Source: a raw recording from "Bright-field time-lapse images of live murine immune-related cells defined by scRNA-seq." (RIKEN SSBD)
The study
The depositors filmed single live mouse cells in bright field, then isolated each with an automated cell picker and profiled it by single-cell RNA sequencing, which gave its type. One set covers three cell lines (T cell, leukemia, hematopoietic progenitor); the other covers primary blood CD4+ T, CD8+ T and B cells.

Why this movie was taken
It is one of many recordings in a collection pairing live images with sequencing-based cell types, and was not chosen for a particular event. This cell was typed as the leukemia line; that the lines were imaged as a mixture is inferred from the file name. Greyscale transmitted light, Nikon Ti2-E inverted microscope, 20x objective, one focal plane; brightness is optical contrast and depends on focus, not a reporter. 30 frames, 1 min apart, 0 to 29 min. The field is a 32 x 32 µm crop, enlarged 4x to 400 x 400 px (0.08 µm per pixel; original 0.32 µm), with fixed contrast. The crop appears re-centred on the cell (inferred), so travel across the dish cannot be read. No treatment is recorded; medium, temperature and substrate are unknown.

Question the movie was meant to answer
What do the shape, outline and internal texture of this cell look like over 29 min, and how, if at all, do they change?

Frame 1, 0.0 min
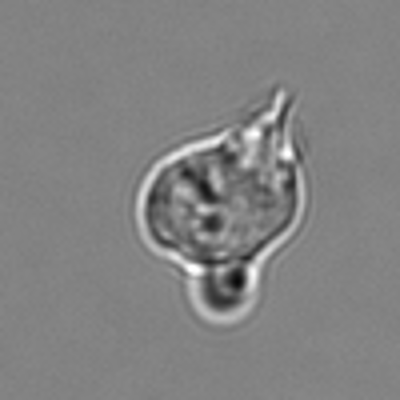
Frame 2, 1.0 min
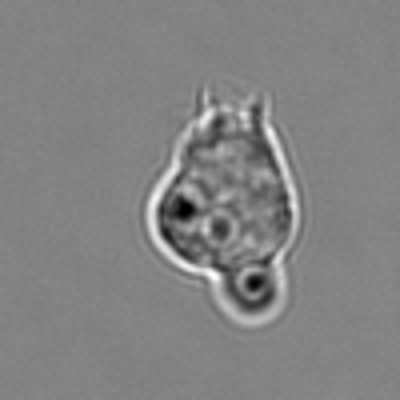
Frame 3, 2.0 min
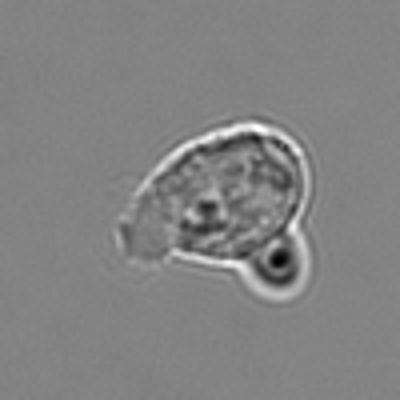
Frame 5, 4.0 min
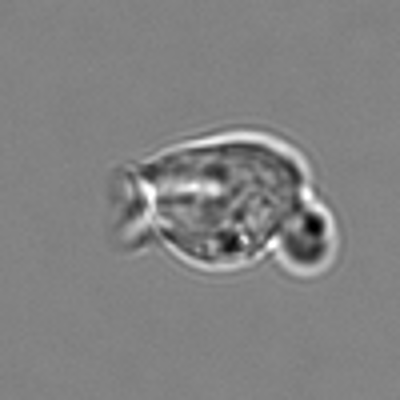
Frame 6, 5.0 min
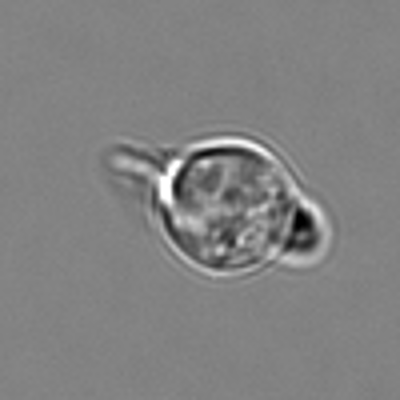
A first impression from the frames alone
The knob is the stable pole: the front wanders widely, yet the path stays nearly straight. Seen: the front swings repeatedly from one side of the travel direction to the other (e.g. 1-2, 14-15, 17-19, 25-26 min), while the knob's bearing drifts much less. Measured in the notes: the path is about 116 µm and the net displacement about 106 µm, a straightness near 0.9 despite front jumps of about 95-125° within a minute. Inference: direction may be stored at the rear (a stable uropod-like pole that biases where fronts succeed), with left-right front errors averaging out. Established: a contractile rear can inhibit protrusion in migrating leukocytes. A shared external bias (gradient, slow flow or substrate alignment) could also straighten the path.

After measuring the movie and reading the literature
Straight-crawling leukemia cell: stable rear, restless front
One mouse leukemia cell crawled about 106 µm in a nearly straight line with its knob at the rear in all 30 frames while its front swung widely, but the movie does not show that the knob steers: the knob predicted the next step better than a simple constant heading in only 13 of 29 steps.

The tests that steering most needs, rear inhibition and headings of neighbours, cannot be run on these crops. Those that could be run do not support it.

A leukemia-line cell crawls for half an hour with a knob behind it while its front swings from side to side. Consecutive crops share a fixed faint background, so the travel hidden by re-centring can be recovered (29 of 29 pairs): 117 µm of path, 106 µm net, straightness 0.91. Speed was about 5 µm/min for 20 minutes, then 2. If the pattern belongs to the camera, dish drift is unlikely rather than excluded.

The contrast between the poles is seen. The knob stayed within 45° of the rear in 30 of 30 frames and turned less than the tip in 25 of 29 intervals; circular SD 17° against 48°. It still swung about 75° in the first three minutes, and the significance of the difference weakens with longer blocks (p 0.002 to 0.25).

The steering idea does not gain from the pixels. The knob missed the next step by 27°, the tip by 44°, yet the knob won in only 18 of 29 steps and 10 of 18 fast ones. It beat a constant heading in 13 of 29 and tied with the cell's own recent heading (15 of 28). For sideways deviations the tip did at least as well (0.57 against 0.48). Whether the knob leads or trails depends on the point tracked, so neither is shown. My draft took anti-correlated turns as memory longer than a step; simulated position noise gives the same, so that is withdrawn.

Of two leukemia cells with a bulb, one went straight. The other kept its bulb's bearing for nine minutes (SD 25°) and wandered, the bulb missing the next step by 64°. None of five other movies shows a comparable run, though most of those cells hardly travel.

The likely account is ordinary persistent amoeboid crawling, with a probable uropod marking the rear of a longer-lived axis. What maintains the axis is untested; an external bias remains possible. The nearest paper opened is PMC8595366, where myosin II makes a strong rear refractory to new fronts in neutrophil-like cells. Uropod stability with persistence in leukemic T cells (PMC2808253) and swinging pseudopods giving straight runs in Dictyostelium (PMC2668753) are also in print. What remains is a description of one cell; one-minute sampling may exaggerate front jumps and make the tip look a poorer guide than it is.

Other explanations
(1) Rear steering. For: knob steadier than tip; a refractory rear is shown in HL60 (PMC8595366). Against: no gain over past heading (15/28) or constant heading (13/29), tip at least as good for deviations, partial t 0.62 against 1.87, second bulbed cell wanders. The interventions it needs (ROCK inhibition, ablation) cannot be run here. About 8%.
(2) Passive trailing, as an account of the knob's angle (compatible with the best explanation). For: free-running towed-knob model r = 0.66. Against: it shares the core point with the measured angle; the lag seen with core steps (0.22 before, 0.57 after) reverses with knob steps (0.62, 0.30) and vanishes at the midpoint. Unproven, about 45%.
(3) Shared external bias. Against, weakly: two spots are still and no drifting particle was seen, but the spots may lie on the optics. Neighbours are cropped out, so untestable. About 15%.
(4) Stage or dish drift: a drift shared with the background pattern cancels, but if the pattern is the camera's, it would add to the path. Steps of 0.3-9.9 µm and 1-12 µm net in other plates argue against. About 2%.
(5) Knob is attached debris: about 10%; it merges into the outline at 11-13 min.
(6) Undersampling of the front: median tip change 37° per frame, so its direction is stale by the next frame. Likely contributes to the tip's poor raw score.

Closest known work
PMC8595366 (opened, passages), the nearest: in HL60 cells in channels a strong rear is refractory to receptor inputs through RhoA/ROCK/myosin II and limits reorientation. Same: stable rear in a polarised leukocyte. Differs: causal optogenetics in 1D; ours is one unmarked cell in the open.
PMC2808253 (opened, passages): microtubules and ROCK signalling support stable uropod and persistent migration in CCRF-CEM leukemic T cells. Differs: human, drugs, ICAM-1.
PMC2668753 (opened, passages): Dictyostelium split pseudopods at about 60° alternate right/left, giving relatively straight runs. Differs: no alternation found here at 1 min (8 sign changes, 15 expected).
Not opened, abstracts only: PMC2920832, PMC13015316.
Left as new: only a description of one mouse leukemia-line cell; no new mechanism.

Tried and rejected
Withdrawn from the earlier draft: anti-correlated turns and the turn-shuffle as proof of heading memory beyond one step, because position noise produces the same correlation. Rejected: core-step lag as evidence of trailing (flips with the tracked point); one-step towed-knob model (6.5° against 9.5°; shared point); front alternation at 1 min (lag-1 r = +0.4). At 2-3 min steps, midpoint track, knob error 17-18° does not beat constant heading 13-15°. Circular-shift p values rest on about 20-25 shifts. Plate15_22 bulb clicks were made on a reduced sheet and are approximate. Processing: the re-centred crop hides travel but was undone by registration; single plane and 4x enlargement can blur thin fronts (hence the tip checks), but cannot create a knob present in 30 of 30 frames; no frames were dropped or averaged per the record; re-centring cannot create 106 µm of background motion. One-minute sampling can exaggerate front jumps.

